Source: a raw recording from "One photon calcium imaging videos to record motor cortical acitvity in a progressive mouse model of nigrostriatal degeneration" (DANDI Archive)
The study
MitoPark mice gradually lose nigrostriatal dopamine neurons. The authors imaged primary motor cortex (M1) in freely moving MitoPark and control mice at several ages during a reach-to-grasp task.

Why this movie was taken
It is one recording of many in a longitudinal collection and was not chosen for what it shows. MitoPark mouse ncb2067, 18-week age point; neurons listed as layer 5 corticospinal. Virally delivered CaMKII-GCaMP6f (brighter as calcium rises) labels excitatory neurons in M1 opposite the dominant paw, seen from the side through a prism GRIN lens with a head-mounted one-photon microscope at 20 Hz. Left: fluorescence with out-of-focus glow; any vessels look dark. Right: same field, local dF/F minus its 25 px blur, zeroed at each pixel's 25th percentile, -0.3% (black) to +4.3% (white); active neurons appear as bright spots, and vessel edges can show with motion or width changes. The clip, 0 to 59.45 s, is an excerpt from late in the session (raw frames 22517-23713 of 24273), 7 raw frames averaged per frame (about 0.35 s), so fast events are blurred. No motion or bleaching correction. No reach times; scale not recorded; view may be rotated or mirrored.

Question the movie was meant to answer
How do M1 neuron activity and skilled movement compare between MitoPark and control mice as striatal dopamine declines?

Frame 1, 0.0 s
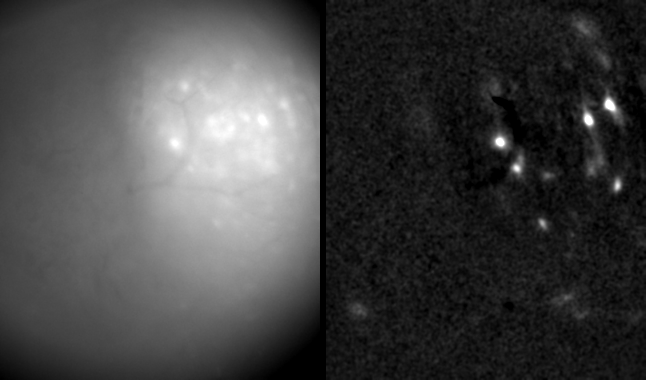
These are excitatory neurons of M1, listed as layer 5 corticospinal cells, whose axons carry motor commands to the spinal cord. Spikes open voltage-gated calcium channels, and the calcium that enters brightens GCaMP6f before being pumped out and buffered over some hundreds of milliseconds. Dopamine reaches this circuit mostly indirectly: striatal dopamine sets basal ganglia output, which shapes the thalamic drive to M1, while direct midbrain input to rodent motor cortex is sparse [PMC13024266]. In MitoPark mice mitochondrial failure slowly kills dopamine neurons. In other work striatal dopamine markers were already markedly reduced by 12 weeks and rotarod performance by 16 to 18 weeks [PMC6940785], so the study asks how M1 firing and reaching change with the loss.

At this moment a small subset is active. Six or so compact somata carry raised calcium while most of the labelled cluster stays near baseline, the sparse pattern expected of M1. Faint streaks run from some of the active cells, roughly parallel, and are probably their dendrites seen side-on. Branching vessels absorb light across the cluster. One of them is darker than its usual level, along its own course and without the bright partner edge a sideways shift would leave, so it probably holds more red blood cells or is wider; neurons are not being silenced there. Without reach times, this activity cannot be tied to movement, nor can one animal show a dopamine effect.

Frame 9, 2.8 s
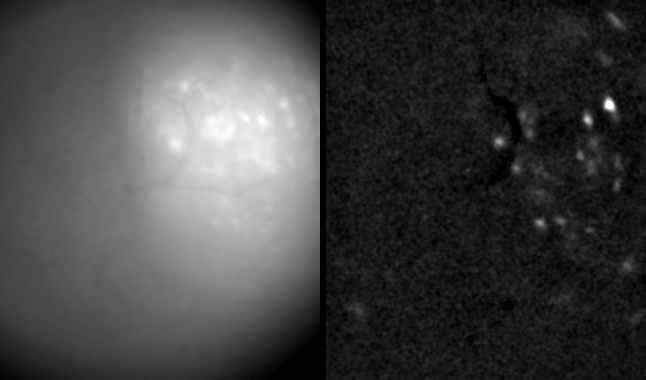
The active subset is changing membership as the cells that were firing at the start wind down at different rates. The bright neuron beside the vessel dims steadily over nearly 3 s, as does its neighbour just below. A single GCaMP6f transient usually fades in well under a second, so these cells probably tapered their firing rather than stopping at once, although a large calcium load would also clear slowly. One neuron near the cluster's outer edge stays bright throughout, which suggests continued spiking, while the cell next to it weakens. The lowest cell of the group brightens again near 1.7 s, probably from a fresh burst, and a few faint somata appear near it by the end.

The diffuse streak below the weakening pair now breaks into small spots, so part of it may be separate, defocused cells rather than dendrite. The vessel's dark band extends over the first 1.4 s into a thinner limb above its bend. Red cells collecting behind a slow or blocked stretch could do this, as could dilation; a tissue shift is unlikely, because the neighbouring vessel branch keeps its position and no bright edge appears.

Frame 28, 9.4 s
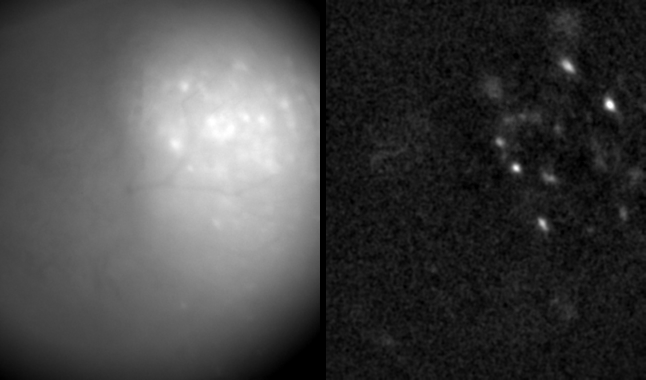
Activity passes through different neurons over these 6.6 s rather than rising across the population. Of two neighbours at the cluster's lower margin, one peaks near 3.5 to 3.8 s and the other near 4.5 to 4.9 s, fading over the next few seconds. A cell inside the cluster bursts briefly at 4.5 s, a cell against the vessel follows near 6 s, then a strongly active one near the vessel's lower bend at 7.3 s, still raised at 9.4 s. Staggered peaks suggest separate input to each cell, though this does not establish a repeating sequence.

The outer-edge neuron declines until about 8.4 s, then fires again, so the sustained spiking I suggested was not lasting. It brightens alongside an upper cell and a lower one, possibly sharing input.

A blood column probably drains from the vessel. Its dark band clears from the thin upper limb first, by about 8.1 to 8.4 s, then from the bend at 8.8 s and from the limb below by 9.1 s, a front travelling several soma widths in about a second. The side branch that the column filled is no longer visible in the raw fluorescence, while the vessel that joins it there is unchanged. Constriction or a focus shift would not clear one branch from end to end, so red cells moving off after a slow or stalled period fit best. In other work cortical capillaries stall spontaneously even in healthy mice, and tissue oxygen falls while they do [PMC12340613]. Whether flow had stopped here cannot be seen.

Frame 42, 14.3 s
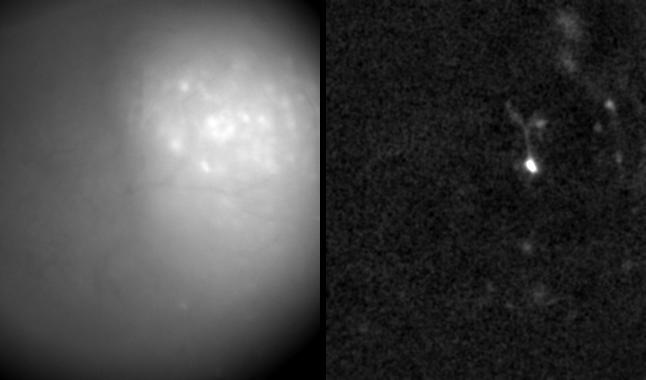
A single neuron takes over as the most active cell while the earlier group quiets. Cells at the vessel bend and lower margin lose calcium by about 11.9 s, the outer-edge neuron peaks near 10.1 s and then declines, and an outer neighbour bursts briefly near 13.3 s. A soma beside the vessel-bend cell is faintly raised at 12.6 s, strong by 13.6 s and brighter still at 14.3 s, so calcium is entering faster than it is cleared, probably during a sustained burst.

Calcium also rises in a process that leaves this soma and forks, probably its apical dendrite. Spikes travelling back from the soma could open dendritic calcium channels, and local dendritic spikes could add to this. The fork is faintly visible by 12.6 s, but the averaging hides which compartment led. The spot beside one branch may be another cell, and the far end of the other branch runs into the vessel, so only its nearer part is clearly separate from the vessel wall.

The vessel's main limb, partly darker again from about 11 s, returns to baseline by 14.3 s. The vessel branch next to it keeps its contrast, so this is more likely a local change in red cells or width than a shift of focus, which also could not explain so large a rise in one soma.

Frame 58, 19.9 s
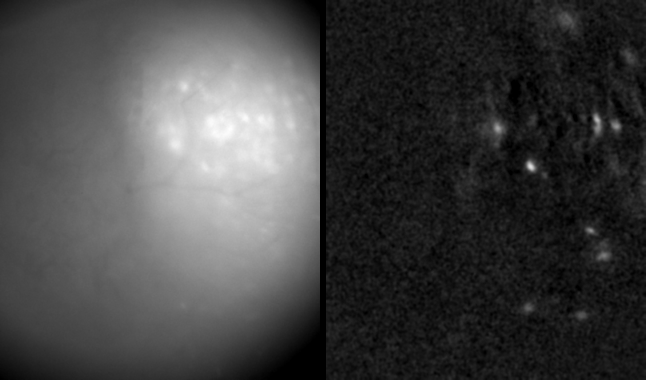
The dominant neuron's burst winds down and activity passes to other cells. Its soma peaks near 15.5 s, stays strongly raised to about 17.1 s, then declines smoothly but remains above baseline at 19.9 s, so it probably kept firing at a falling rate. The straight process above it loses about half its brightness by 17.1 s while the soma keeps most of its own. Dendritic transients are faster than somatic ones in layer 5 cells of visual cortex [PMC6974354], which fits this; a weaker dendritic signal could also explain it.

A small spot beside the soma rises at 17.1 s and fades, probably a neighbouring cell. Two outer cells and one below the cluster are active by 18.2 s, and a neuron across the vessel and two distant lower ones by 19.9 s. Dark gaps among the upper cells from about 19 s coincide with a small sideways tissue shift, so some of the brightening there may not be calcium.

A bright arc follows the vessel from 14.7 s and again at 16.1 and 18.2 s. It lies centred on the vessel and spares the vessels beside it, so that vessel was probably narrower or carrying fewer red cells. The near part of the earlier fork runs clear of this arc and meets it only at its far end, so it remains a probable dendrite.

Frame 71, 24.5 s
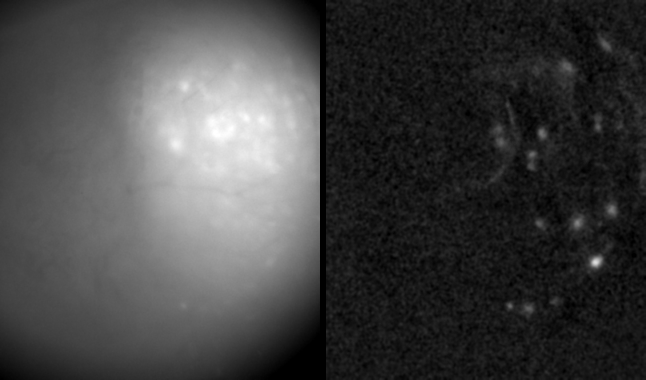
Activity passes from the main cluster to neurons below it, while a small distant group fires in overlapping bursts. A strong burst probably drives an outer neuron to its peak near 20.6 s, and it then declines to near baseline by 24.5 s. The neuron brightest at 19.9 s weakens as the cell directly above it peaks near 21.5 s, so these are two adjacent neurons with different timing. A neuron across the vessel peaks near 22.0 s. All three fade by 24.5 s.

Four cells in a distant lower row are recruited within about 1.4 s: one peaks at 20.3 s, another at 21.0 s and two together at 21.7 s. The last two then decline in parallel, but the one that peaked at 21.0 s dips and rises again from 23.1 s, remaining raised at 24.5 s. Shared input could start such a cluster, yet the separate timings argue against a whole-field shift and against one common drive throughout.

From 23.1 s several neurons just below the cluster gain calcium, one most strongly by 24.5 s, while upper cells quiet. The arc along the vessel returns while neighbouring vessels stay unchanged, again favouring a change in its red cells or width. A second faint line elsewhere in the cluster at 23.8 s is too brief to identify.

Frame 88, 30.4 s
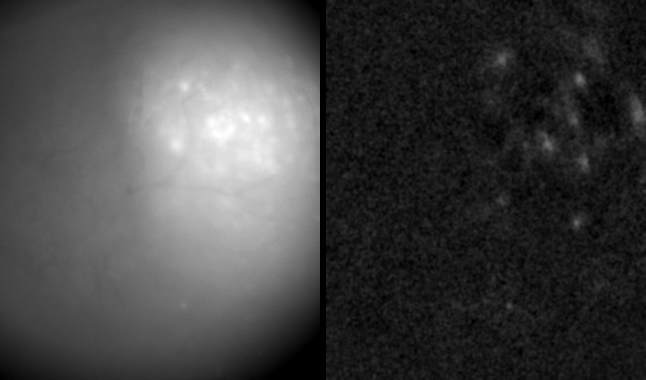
Neurons below the cluster finish their bursts at different times, and by 30.4 s activity has moved back into the cluster. The strongest of them at 24.5 s stays high at 25.5 s, then loses calcium through 27.3 s as a neighbour rises briefly beside it. Against that decline, three well-separated neurons, one in the upper cluster, one near the vessel and one in the row below, peak together at 25.9 s; brief shared input is possible, though one coincidence cannot show it. In the same lower row the middle cell falls, then rises again to a peak near 28.3 s. Two separate bursts explain that better than slow clearance, and the fall of its neighbours argues against a shared rise.

The upper-cluster cell and the one near the vessel are still raised at about 27.3 s, then weaken. By 30.4 s other spots brighten close to where they were, probably different neurons, though smeared edges leave some of these weak rises uncertain.

The vessel's bright line extends along its lower branch by 25.5 s, then fades by 27.3 s. Neighbouring vessels do not change and the tissue hardly shifts at 25.5 s, so fewer red cells or a narrower lumen is likelier than displacement.

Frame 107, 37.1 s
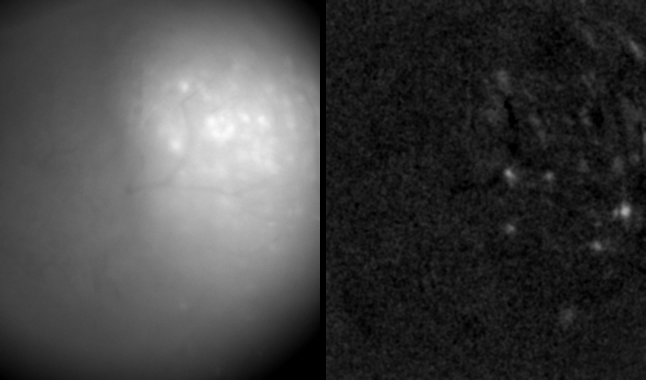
Activity within the cluster passes between cells, and by 37.1 s the most active neurons lie along its lower edge and below it. Two central neurons are strongly raised together by 31.5 s and lose calcium over the next 2 s. Shared input could explain their overlap, but one coincidence cannot show it. As they fade, a neighbour beside one of them, a compact outer cell and a few lower cells brighten at 33.6 s. A different cluster neuron leads at 35.0 s.

Dark gaps and parallel streaks cross the cluster near 34.6 s and again at 36.0 s, when the tissue shifts sideways by a small fraction of a soma width, perhaps because the animal moved. One neuron below the vessel is already raised then and weakens by 37.1 s, when other compact cells, one strongest near the outer edge, become active. Their separate timing supports real calcium entry.

The vessel's dark band has returned along its main limb and lower branch. It outlasts the shift, and the vessels beside it keep their contrast, so a focus change explains it poorly; more red cells or a wider lumen in that vessel is likelier. The side branch that emptied near 8.8 s stays clear.

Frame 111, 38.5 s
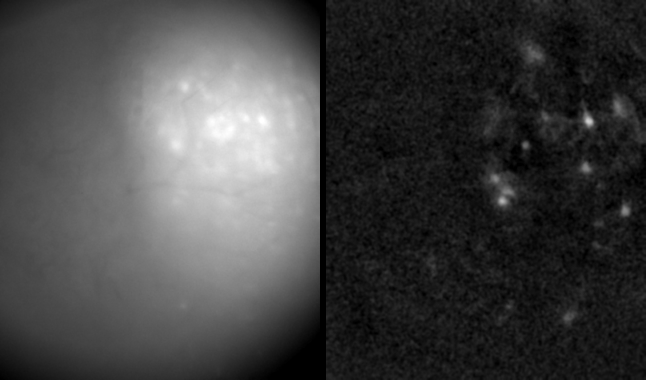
Several neurons burst in quick succession, and two of them probably show calcium entering their apical dendrites. The outer-edge neuron is brightest around 37.4 to 37.8 s, with a thin process tapering away from its soma; the process fades by 38.1 s, before the soma dims much. A neuron inside the cluster, faint at 37.8 s, brightens through 38.5 s with a similar process pointing nearly the same way. Parallel apical dendrites are expected of layer 5 pyramidal cells, and back-propagating spikes could carry the calcium signal into them.

Near the vessel's lower bend, the upper cell fades by 37.8 s. A neuron just below it rises sharply at 38.1 s, and two close neighbours strengthen by 38.5 s as it dims slightly. This stagger fits local shared input with different spike timing, though scattered light blurs their borders.

The vessel's dark band clears from the upper part of the limb between 37.4 and 37.8 s and from the lower branch over the next 0.7 s, while nearby vessels stay the same. That order fits a column of red cells moving on along the vessel, in the same direction as near 8.8 s, better than a shift of focus or a slow constriction. It would not by itself make compact somata brighten.

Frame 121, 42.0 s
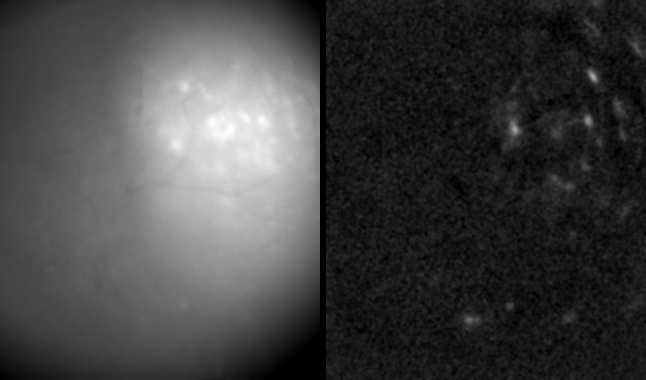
The neuron inside the cluster sustains its burst longest, while activity around it passes to other cells. Its soma peaks near 39.2 s, stays strongly raised to 41.3 s and weakens by 42.0 s; over about 3 s, continued spiking at a falling rate is more likely than slow clearance of one transient. Its probable apical dendrite weakens by 40.2 s and recovers faintly near 40.6 s before fading, so back-propagating spikes may have reached it intermittently, though so thin a signal is close to the noise. Two neighbours peak with it at 39.2 s but decline within about a second, so any shared drive was brief.

At the vessel bend, the lowest cell fades first and the upper one peaks near 39.5 s, then loses calcium by 40.9 s. A cell beside the vessel is active at 40.2 s, and a separate spot just below it strengthens by 42.0 s, together with an upper outer neuron and a distant lower one.

Lines follow the vessel from 39.2 to 40.2 s and then vanish. They lie on the vessel's own course while neighbouring vessels stay the same, so they probably mark a brief fall in its red cells or width and are not dendrites.

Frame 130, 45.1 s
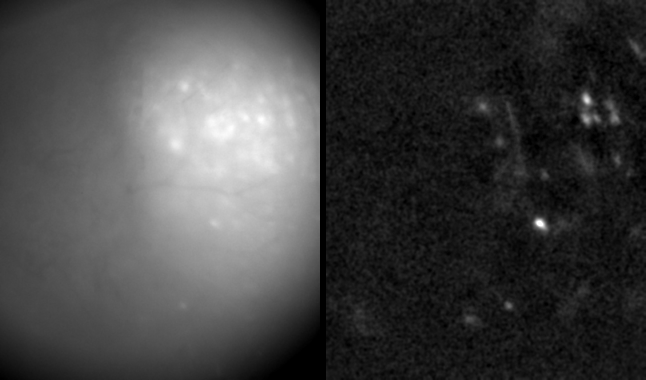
One neuron below the cluster begins a strong burst while a tight group of outer cluster cells is recruited in steps. The lower neuron is barely raised at 44.1 s, strongly active by 44.8 s and brighter at 45.1 s, when its soma also stands out in the raw fluorescence. So fast and local a rise fits calcium entry during closely spaced spikes better than a focus shift. In the outer group, two adjacent cells separate from a diffuse signal by 44.1 s, one above them joins by 44.8 s, and others alongside strengthen by 45.1 s. Shared local input could recruit them, though spikes cannot be ordered at this resolution.

Another outer soma brightens at 43.0 s with a thin process above it, probably an apical dendrite, which fades by 44.8 s. A distant lower cell stays raised to about 44.1 s, then weakens.

The line along the vessel forks at 44.1 s, vanishes by 44.8 s and partly returns at 45.1 s. The tissue barely moves over these frames and nearby vessels change little, so displaced edges are unlikely; gaps and bunches of red cells passing along the vessel would change it this quickly.

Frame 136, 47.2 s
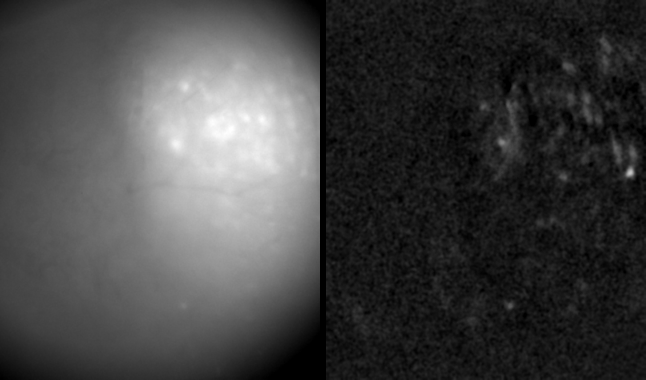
The lower neuron's burst ends, and by 47.2 s the strongest activity lies at the cluster's outer edge. The lower soma stays bright to 45.5 s, then loses most of its calcium by 46.5 s. A decline over about 1 s fits spiking that stopped or fell sharply, followed by calcium clearance; a weak spot beside it outlasts the peak and is probably a neighbour. The outer group remains active together to 45.8 s, gains another cell at 46.2 s and then weakens, so any shared drive was probably brief.

Beside the vessel, the upper cell peaks near 45.5 s and the one below it near 46.2 s. An outer-edge neuron, not the one that led at 37.4 s, rises from 46.2 s and stays strong. The process above it could be an apical dendrite, but at 47.2 s similar streaks and dark gaps cross the cluster as the tissue shifts slightly, so displacement may contribute.

The line along the vessel reaches its lower branch at 45.5 to 45.8 s, then retreats, before the tissue shifts. Displacement therefore does not account for it, and passing changes in the vessel's red cells or width remain the better reading.

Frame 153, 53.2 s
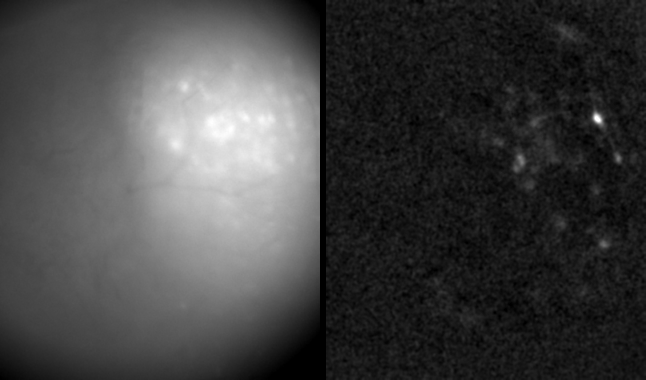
Bursting passes through three sites: a neuron near the outer edge, cells beside the vessel and a soma in the upper outer cluster. The outer cell, strongly active by 49.3 s, sits beside the one active at 47.2 s and is probably a different neuron, since the vessel-side cell has not moved. It stays raised past 51.1 s, then loses calcium, which suggests about 2 s of sustained spiking that tapers off.

Beside the vessel, an upper cell bursts first, near 48.6 s, the lower cell follows near 49.0 to 49.3 s, and several somata above it are raised near 50.4 s. A vessel-bend neuron appears sharply by 51.1 s and dims as its neighbour becomes distinct at 52.1 s. Local shared input could produce this stagger.

The upper outer soma is faint at 52.1 s and strongly active by 53.2 s. A thin process now runs between it and the fading outer cell, perhaps either cell's dendrite.

The dark gaps at 48.3 s coincide with one of the largest tissue shifts of the recording, still only a small fraction of a soma width, and these compact rises outlast it. The brief vessel arc at 50.4 s is more likely a change within the vessel.

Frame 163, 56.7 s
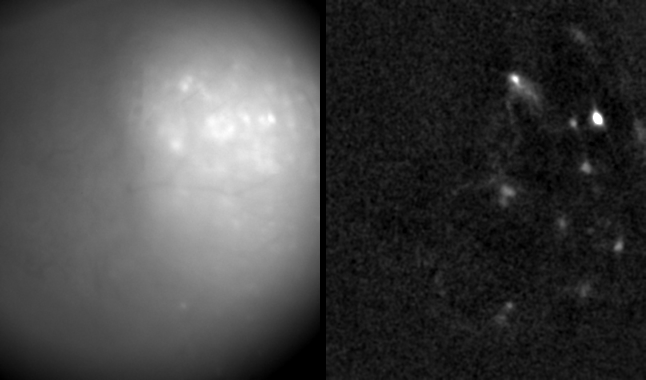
One neuron in the upper outer cluster sustains and strengthens its burst through most of this interval, and several others join by 56.7 s. Its soma grows from 53.2 s to the top of the display range and roughly doubles its raw signal by 56 s, so calcium entry outpaces clearance, probably through repeated spiking, before it levels off. The thin process below it outlasts the fading outer cell, so it more likely belongs to this soma. A second process in line with it stands out on the opposite side by 54.9 s. One is probably the apical dendrite and the other a basal dendrite, filled by back-propagating spikes. Both weaken by 56.7 s while the soma stays bright.

Below the cluster, a small cell peaks near 53.9 s and fades within about 1 s; its diffuse neighbour lasts longer. An upper cell strengthens from 55.6 s, but its smeared tail may be defocus.

The vessel's branching outline appears, vanishes at 54.9 s and returns, with little tissue movement and no matching change in the vessels beside it. This favours passing changes in its red cells or width, and gives no reason to doubt the cells appearing at 56.7 s.

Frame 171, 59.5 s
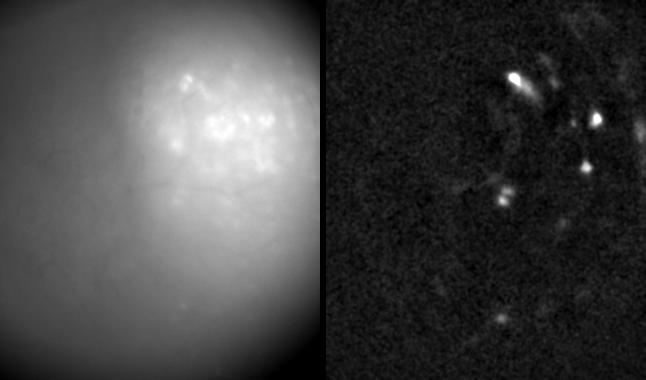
Two neurons hold long bursts while cells around them join and drop out. The upper cell gains calcium steadily from 56.7 s, nearly tripling its raw signal by 59.1 s, and is still near that peak at 59.5 s. Its tail brightens too, but then fluctuates with the vessel lines while the soma keeps rising, so it is not simply this cell's dendrite; a defocused neighbour or light near the vessel probably contributes. The upper outer soma, active since about 52 s, remains high but has lost over a third of its raw signal by 59.5 s, so its firing is probably tapering. From 58.4 s a lobe beside it suggests an adjacent cell joining.

A small neighbour peaks near 57.7 s and fades by 59.5 s. The cell below jumps sharply between 58.4 and 59.1 s, probably a new burst. At the vessel bend, two cells strengthen together but vary separately, arguing against motion alone.

The vessel line appears at 57.7 s, weakens, returns at 59.1 s and nearly vanishes at 59.5 s. It stays centred on the vessel, and the tissue shifts little, so displacement explains it poorly; quick changes in red-cell content fit better than constriction, which is usually slower.

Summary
M1 layer 5 corticospinal neurons carry motor commands to the spinal cord; these excitatory cells are listed as that type. Spikes admit calcium, and GCaMP6f reports it until the cell clears it. Activity stayed sparse, with about 3 to 14% of roughly 100 ever-active sites raised at any moment, in changing subsets. Neurons active at 0.0 s gave way to staggered peaks at 3.5 to 9.4 s, and one neuron dominated from about 13.6 to 17 s. Activity reached distant lower cells near 20 s and cells below the cluster at 23 to 27 s. Later bursts included a cluster neuron at 38.5 to 41.3 s, a lower neuron at 44.8 to 45.5 s and an outer neuron at 49.3 to 51.1 s. Two long bursts overlapped at the end, one from about 52 s and one from about 55 s; both were still strong at 59.5 s. Some somata showed probable dendritic calcium. One vessel lost a dark column, probably red cells, between about 8 and 9 s, and a side branch stayed clear afterwards; its later flicker was confined to that vessel. Small tissue shifts near 19, 34 to 36 and 47 to 49 s streaked the cluster, so some weak changes then may not be calcium.

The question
This movie does not answer the question. It shows only that some M1 excitatory neurons in this 18-week MitoPark mouse still produce strong, individually timed calcium signals; 0.0, 19.9, 37.1 and 59.5 s show different active subsets, and 44.8 to 46.5 s shows one neuron's burst start and end. Without a matched control group, an earlier age analysed in the same way or a dopamine measurement, I cannot call this activity normal, reduced or excessive. Without reach times or video, it cannot be linked to skilled movement. In-plane shifts stayed within about a tenth of a soma width, largest near 36 and 48 s, which is still a reason to correct motion before comparing groups. Answering needs tracked neurons, reach-aligned activity and success rates across ages and genotypes.

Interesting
1. Some neurons stay raised for several seconds, notably the upper outer soma from 52 to 59.5 s. Decay times across this field range from about 0.8 s to over 4 s, so the indicator alone does not set them; in slices GCaMP6f decay slowed only about 1.5-fold after ten spikes [PMC12045362]. Sustained spiking is likely (moderate confidence), though slow clearance in heavily loaded cells could prolong the signal. Full-rate traces, compared with isolated transients in the same cells and with controls, would help; simultaneous electrophysiology would be decisive.

2. Probable dendrites dim before their somata (17.1 s, 38.1 s, 56.7 s). Dendritic transients are faster than somatic ones in layer 5 cells of visual cortex [PMC6974354], or back-propagating spikes may reach these branches less effectively as a burst ages. Confidence is low to moderate, because the processes are faint. Motion-corrected two-photon imaging of soma and dendrite together could test this.

3. A dark column clears along one vessel branch between about 8 and 9 s, as a front, and the branch stays clear for the remaining 50 s while its neighbour is unchanged. Red cells leaving a slow or stalled capillary is the likely reading (moderate confidence); such stalls occur spontaneously in healthy mice and lower local oxygen [PMC12340613]. Labelled plasma with line scans would show flow, and counting such events in controls would show whether dopamine loss matters.

